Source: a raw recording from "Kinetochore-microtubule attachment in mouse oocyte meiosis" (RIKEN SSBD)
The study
The authors ask how the stability of kinetochore-microtubule attachments is regulated in space and time during meiosis I in mouse oocytes, considering Aurora B/C kinases, PP2A-B56 phosphatase, BubR1 and Cdk1.

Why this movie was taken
It is one of a set of oocytes expressing mEGFP-BubR1, wild type or a mutant (the archive names 3A). Which form this oocyte had is not recorded; the file name says "BubR1-CAD", which the record does not explain. Left panel: confocal fluorescence, maximum projection of 17 planes 1.5 µm apart; green is mEGFP-BubR1, magenta is H2B-mCherry (chromosomes). Right panel: transmitted light, middle plane only. Field 30 µm, 0.068 µm per pixel. 65 frames, about 15 min apart, 0 to 958.6 min; 22 are missing and black. The stage at the first frame is not recorded, and no treatment is stated. Whole-field jumps are probably re-centring. Images are smoothed, gamma 0.8, with one fixed contrast per channel, so a weak channel can show mostly background; bleaching is uncorrected. Projection hides depth.

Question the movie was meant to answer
Where is the expressed BubR1 over time, and how do the chromosomes behave in an oocyte expressing it?

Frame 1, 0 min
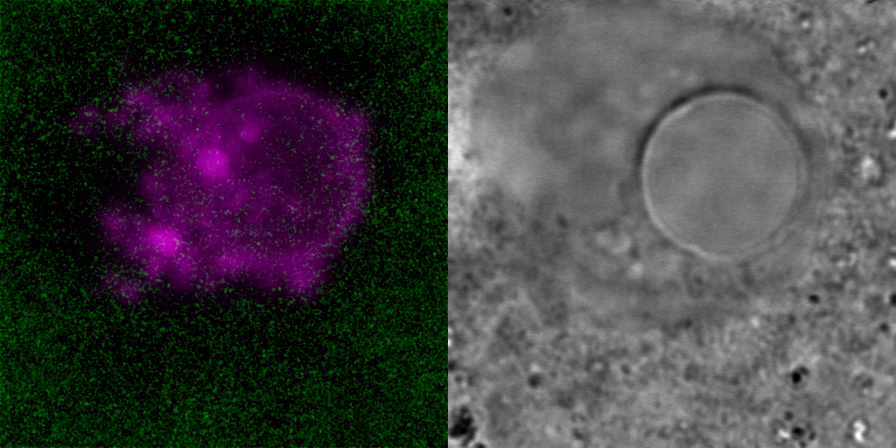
This is a mouse oocyte still arrested in meiotic prophase I. Its large nucleus, the germinal vesicle, is intact: a smooth area about 20 µm across, clear of the granular cytoplasm, holding a nucleolus roughly 11 µm wide. H2B-mCherry shows chromatin that is decondensed, spread as a diffuse, clumpy mass beside and around the nucleolus, with a few bright foci that are probably clustered pericentromeric heterochromatin. No individual bivalents can be made out.

When meiosis resumes, rising Cdk1 activity normally breaks down the nuclear envelope and condenses the chromosomes into bivalents. Microtubules then assemble a spindle without centrosomes, and kinetochores capture them over several hours. From other work, Aurora B/C phosphorylates kinetochore proteins and destabilises attachments, while PP2A-B56, recruited by BubR1, opposes this. BubR1 also belongs to the spindle checkpoint that restrains anaphase. The experiment asks where expressed BubR1 goes and whether the chromosomes align and segregate.

For now mEGFP-BubR1 marks no chromosomal site. Its faint, grainy signal is lower over the nucleus than the cytoplasm, which fits a cytoplasmic pool kept out by the envelope, but at this level noise and autofluorescence could explain much of it. With no spindle, kinetochores have nothing to attach to yet.

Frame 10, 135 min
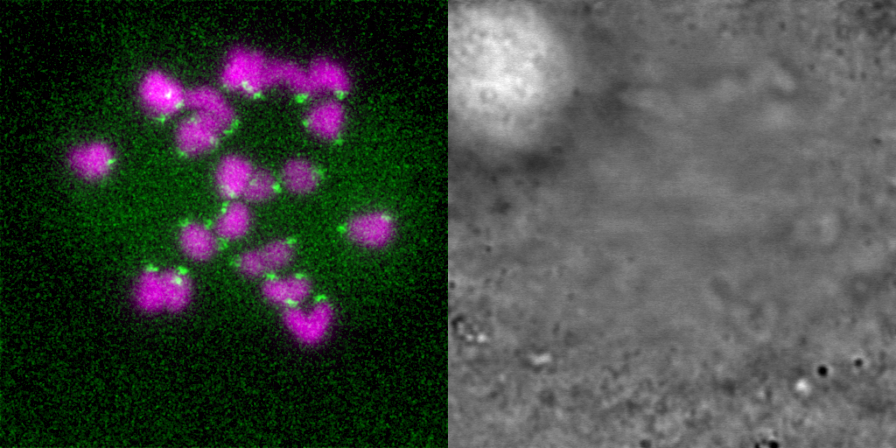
The oocyte has resumed meiosis and is now in prometaphase I. Its nuclear envelope probably became permeable between 15 and 30 min: mEGFP-BubR1, excluded from the nucleus at 15 min, surrounds the nucleolus at 30 min and is stronger there than in the cytoplasm outside. At that time the nucleolus has only shrunk slightly and part of the nuclear outline remains; both are gone by 45 min, so leakage preceded visible breakdown, as expected when Cdk1 activity rises. The chromatin draws into threads by 30 min and a tangled cluster by 45 min, then resolves by 90 min into compact bivalents that remain scattered, with no plate yet.

mEGFP-BubR1 appears as a few weak foci at 45 min and bright puncta on most bivalents by 90 min. Their position at bivalent ends marks kinetochores, since mouse chromosomes are telocentric. This recruitment fits unattached or unstably attached kinetochores, though attachment itself is not labelled. Many puncta on outlying bivalents face the centre of the group, which suggests that an unseen microtubule ball is drawing kinetochores inward. A BubR1 haze still fills the former nuclear region, which strengthens the earlier reading of a cytoplasmic pool once kept out by the envelope, and its excess over the cytoplasm suggests that something there retains it.

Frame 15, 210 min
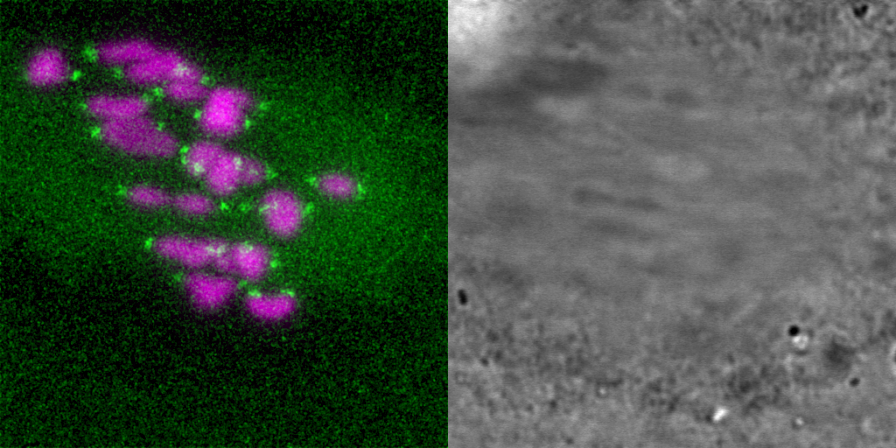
The oocyte is bi-orienting its bivalents as the spindle becomes bipolar. By 165 min several bivalents carry mEGFP-BubR1 puncta at opposite ends, and by 210 min many are elongated along a shared axis, with puncta projecting beyond the chromatin. Homologous kinetochores are therefore probably being pulled toward opposite poles, with chiasmata resisting. The scattered group has gathered into a loose, oblique band roughly across that axis. Faint parallel striations in transmitted light run the same way, and the BubR1 haze has lengthened along it, consistent with a spindle, though organelle exclusion could also shape the haze.

Congression is incomplete. One bivalent has paired, opposed puncta yet lies off the band toward one pole, so opposed kinetochores do not guarantee alignment. Another, at the band's edge, is bent with its puncta on the same side, so it has probably not bi-oriented.

BubR1 remains on kinetochores of stretched bivalents. It could be recruiting PP2A-B56 to stabilise their attachments, or reporting that these are still immature; the signal alone cannot say which.

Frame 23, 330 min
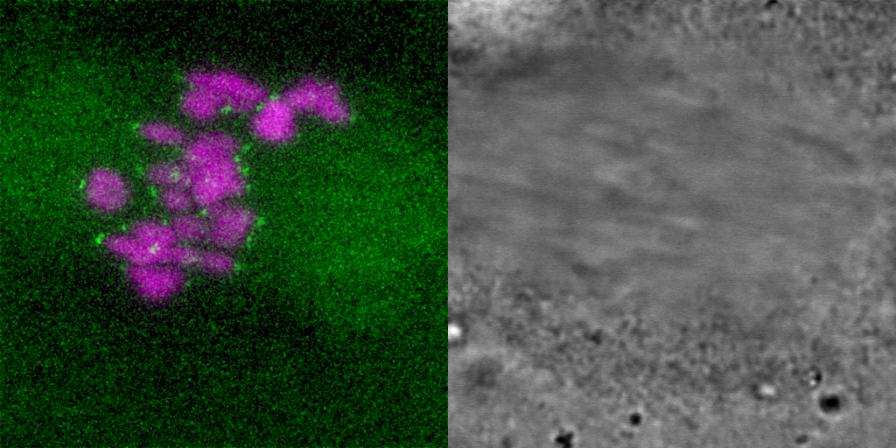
The oocyte is still in prometaphase I, gathering most of its bivalents into a tighter but irregular plate. The scattered band of 210 min closes up by 315 min, so bi-oriented bivalents are probably being balanced near the spindle equator. Striations and plate tilt together, which suggests that the spindle, or the whole oocyte, has rotated.

Congression remains incomplete. The outlying bivalent moved further poleward, reaching about 10 µm from the plate by 285 min. It is absent from 315 min, when it may have rejoined the group or left the imaged volume. At 330 min another bivalent lies off the plate on the opposite side, and several jut out at one end; no homologues have separated.

mEGFP-BubR1 puncta have weakened at most kinetochores, especially after 255 min. The surrounding haze has not dimmed and is stronger toward one pole, so bleaching alone is a poor explanation. Net loss from kinetochores fits maturing attachments, though focus and unseen Cdk1 or Aurora B/C changes could contribute.

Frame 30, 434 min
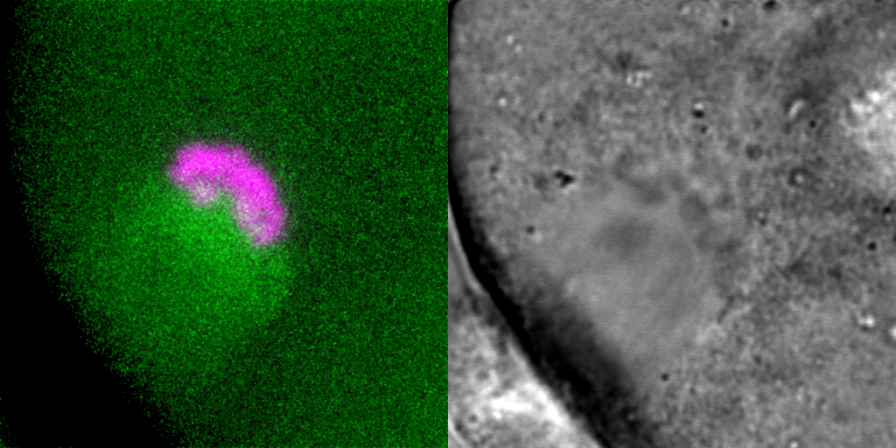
The oocyte has probably left prometaphase I, with anaphase I beginning during the unrecorded hour after 344 min, though no homologues are seen separating. At 344 min the plate was still irregular, one bivalent lay well off it, and mEGFP-BubR1 puncta marked stretched kinetochores. By 404 min the chromatin is a small, blurred cluster near the cortex holding about half the H2B signal and half the projected area of the plate, as expected if one set of homologues has moved out of the imaged volume. By 419 min it has compacted into a crescent 9 to 10 µm across, too tightly packed to show individual chromosomes, and it changes little by 434 min.

The crescent is therefore probably one segregated set. In another oocyte of this series, where two sets are seen moving apart, one set compacts into the same kind of crescent within about 30 min. Its partner and a polar body are not identifiable here, so a stacked or bent plate remains possible.

BubR1 puncta are no longer detectable, while haze is stronger than before in the organelle-poor, probably spindle-derived zone between crescent and cortex. That argues against bleaching alone and fits checkpoint silencing, although blur may hide weak puncta. A fainter H2B-positive patch on the crescent's concave side at 419 min, smaller and closer by 434 min, could be the rim of a bowl-shaped mass seen in projection, or lagging chromatin joining it.

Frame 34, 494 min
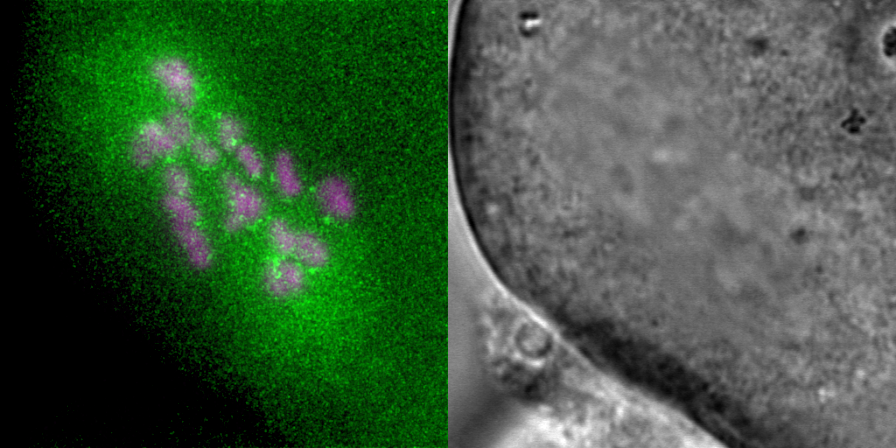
The oocyte has probably completed meiosis I and is now in prometaphase II. An H2B-positive mass appears beyond the oocyte's border at 464 min, about 20 µm from the crescent. This is probably first-polar-body chromatin, so the crescent was most likely the set kept by the oocyte, and the bent-plate alternative looks unlikely.

The crescent stays compact, about 10 µm long, through 449 min. By 464 min it has straightened and lengthened to about 13 µm while remaining one mass, and mEGFP-BubR1 puncta have reappeared on it. By 494 min it has opened into separate chromosomes, spread over about 17 to 18 µm. BubR1 therefore returns as the mass begins to loosen and before the chromosomes disperse, which fits rising Cdk1 activity and kinetochores that lack mature attachments, and shows that the earlier loss was reversible. These chromosomes are probably dyads, but sister chromatids are not resolved.

The BubR1 haze now reaches beyond both ends of the chromosome group, within an organelle-poor zone along the cortex. A meiosis II spindle is probably assembling there, parallel to the surface. No plate has formed.

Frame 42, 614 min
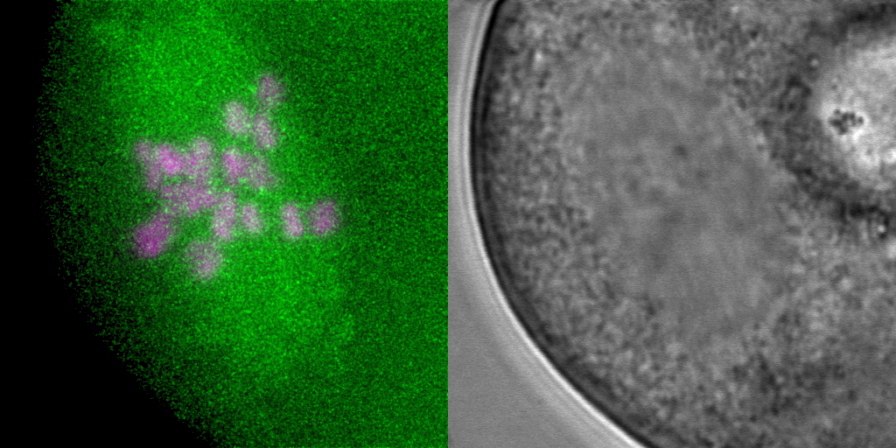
The oocyte is trying to align its chromosomes on a bipolar meiosis II spindle, but they do not hold a tight plate. At 509 min one chromosome still lies well off the group toward a pole; by 539 min it can no longer be picked out there, although another lies off the group on the opposite side. By 554 min most chromosomes form a loose band across the organelle-poor zone. mEGFP-BubR1 haze flanks the band on both sides, as expected for two half-spindles. By 599 to 614 min the group has loosened again, with chromosomes straying on both sides. Unbalanced pulling or unstable attachments could do this, although a turning spindle would also broaden the projected group.

BubR1 puncta are bright through 509 min and weaker by 539 min; from 554 to 614 min only a handful stand out, without further decline, while the haze strengthens. Most kinetochores have therefore probably lost BubR1 without full alignment, perhaps because attachment matters more than position, and the few that keep it may still lack mature attachments. No anaphase is visible. In other mouse eggs, metaphase II arrest forms even when the checkpoint is disabled, because Emi2 inhibits the APC/C [PMC1794241].

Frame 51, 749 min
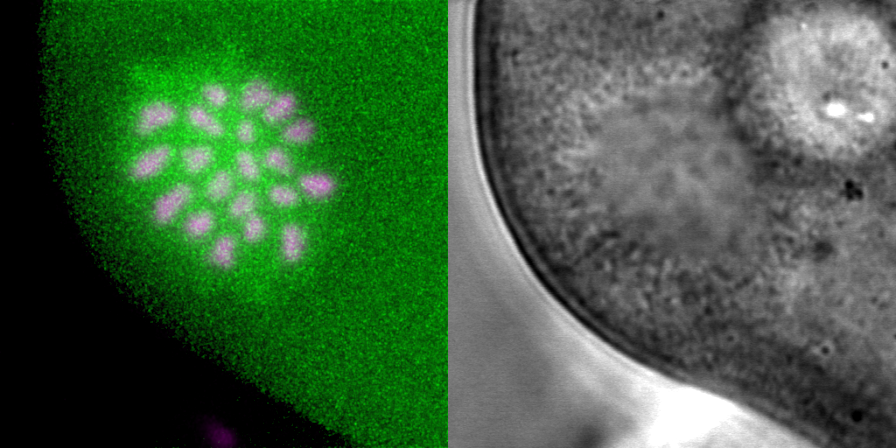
The oocyte is probably holding at metaphase II, with its spindle turned so that we look along its axis. Between 629 and 704 min the irregular band opens into a rounded rosette, and by 749 min about 20 evenly spaced bodies fill a disc roughly 13 µm across. Twenty is the dyad number expected in a mouse egg, so the count supports a balanced meiosis I, although it cannot show which homologue each dyad represents or exclude compensating errors.

mEGFP-BubR1 haze changes with them, from two flanking zones to a rounder area around and between the chromosomes, as the organelle-poor zone shortens. An end-on spindle explains all three changes, although spindle shortening or collapse could look similar in projection. Much of the looseness at 614 min was therefore probably early turning rather than failed alignment.

A few BubR1 puncta persist through 644 min and are gone by about 660 min despite strong haze, so the last kinetochores probably reached mature attachment while the rosette was opening. The dyads have not visibly separated. Faint H2B-positive material outside the oocyte is probably polar-body chromatin.

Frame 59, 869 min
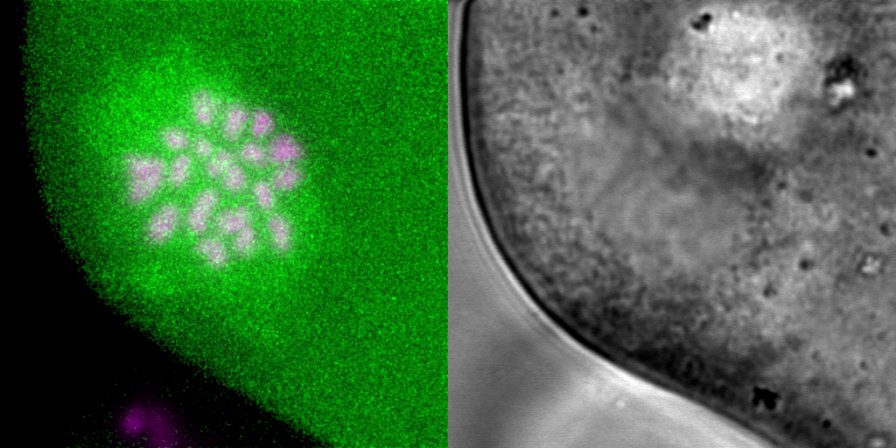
The oocyte is still holding at metaphase II, but its chromosome disc opens and closes on the way. At 824 to 839 min a gap 2 to 3 µm wide cuts into the disc from its cortical side, and several dyads crowd into a row along one edge of it. The two parts stay joined on the side away from the cortex, and by 869 min the gap has closed and around 20 bodies again form one rounded group roughly 12 µm across, some touching or overlapping. A passing tilt or bend of the plate, or briefly uneven spindle forces, could do this. Because the parts rejoin, it was not anaphase, although separation along our line of sight would stack in projection. Arrest for two more hours fits the known role of Emi2 in restraining the APC/C until fertilisation.

mEGFP-BubR1 haze spreads beyond the chromosomes on two opposite sides by 809 to 824 min and remains there at 869 min, while the organelle-poor zone lengthens along a similar direction. The spindle has therefore probably tilted away from a strictly end-on view at about the time the gap appears, although cytoplasmic rearrangement could contribute.

Kinetochore BubR1 puncta have not returned, which suggests that attachments stayed stable despite this disturbance.

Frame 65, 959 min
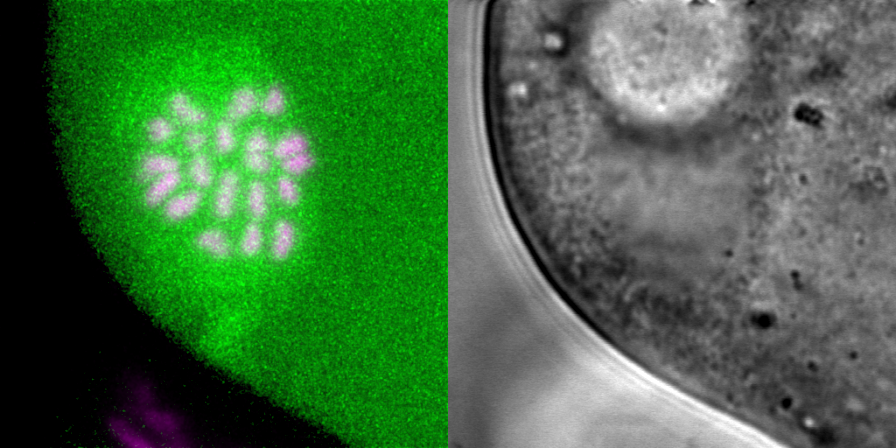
The egg is still holding at metaphase II when the recording ends, nearly seven hours after its chromosomes first formed a loose band. Roughly 20 bodies remain in one disc about 11 to 12 µm across, shifting only slightly, and no second set emerges. This extends the earlier support for arrest, probably by Emi2, without excluding separation along our line of sight.

mEGFP-BubR1 haze stays around the chromosomes and on two opposite sides, with a patch reaching toward the cortex that changes shape between times. A tilted spindle still fits, and there is no sustained elongation to suggest anaphase. Kinetochore puncta have not returned, so attachments have probably stayed stable.

Across both divisions, BubR1 loaded onto kinetochores before alignment and faded as attachments probably matured, while the spindle-region haze persisted. This oocyte therefore probably completed meiosis I with BubR1 expressed, but a single cell of unrecorded genotype cannot show what the wild-type or mutant protein contributed.

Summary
Meiosis I separates homologues, so their kinetochores must attach to opposite spindle poles before cohesion along the chromosome arms is cut. This oocyte began in prophase arrest. Its nuclear envelope probably became permeable between 15 and 30 min, when mEGFP-BubR1 entered the nuclear region, and the nucleolus and nuclear outline were gone by 45 min. BubR1 loaded onto the kinetochores of condensed, scattered bivalents by 90 min. By 210 min many bivalents were stretched along a shared axis, and they gathered into an irregular plate by 315 to 344 min as BubR1 puncta weakened. Anaphase I probably began in the unrecorded hour before 404 min, when about half the H2B signal remained in view. At 404 to 449 min a small chromosome mass carried no detectable puncta, and probable polar-body chromatin was seen at 464 min.

BubR1 returned to kinetochores by 464 min as the mass began to lengthen, before the chromosomes dispersed by 494 min. It weakened as they formed a loose band, lingered on a few kinetochores to 644 min and was gone by about 660 min. About 20 bodies, the expected dyad number, filled a rosette at 749 min. The rosette was split by a passing gap at 824 to 839 min, then stayed together to 959 min, which fits metaphase II arrest with the spindle seen nearly end-on.

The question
The movie answers it partly. Location is the clearer half. mEGFP-BubR1 is not detectably on chromatin at 0 min, marks kinetochores of stretched bivalents at 210 min, and returns for meiosis II. It is not evident at kinetochores at 749 or 959 min, while a haze persists around the spindle region. Chromosomes bi-orient imperfectly, probably segregate in meiosis I, then hold at metaphase II.

Anaphase I itself was not recorded, attachments were not labelled, and projection hides depth. With one oocyte, unrecorded genotype and no control, the movie cannot show whether this BubR1 recruited PP2A-B56 or altered attachment stability. Other work reports that BubR1 can stabilise attachments in meiosis I without being at kinetochores [PMC7072534], so the puncta may not mark every place where it acts.

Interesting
1. The mEGFP-BubR1 haze holds steady from 180 to 344 min, then rises two- to threefold by 959 min, and the cytoplasm around it rises too, despite fixed contrast and uncorrected bleaching. The protein could be accumulating through continued translation or reduced degradation. I am moderately sure of the rise, less of its cause, because imaging depth changes when the field is re-centred. Whole-cell quantification, with cycloheximide or proteasome inhibition, would test it.

2. A bivalent lay well off the plate at 344 min, yet anaphase probably began within the next hour. The meiosis I checkpoint responds only weakly to a few misaligned chromosomes in other mouse oocytes [PMC3898714], or the bivalent may have aligned unseen. Confidence is low. Faster imaging with Mad2 and an APC/C substrate reporter would separate these.

3. The metaphase II disc opens along a gap 2 to 3 µm wide at 824 to 839 min and closes by 869 min, with no return of BubR1 puncta. The plate may have tilted or bent, or spindle forces may have been briefly uneven. I am confident of the gap, but not of its cause. Tubulin labelling with faster three-dimensional imaging would test it.

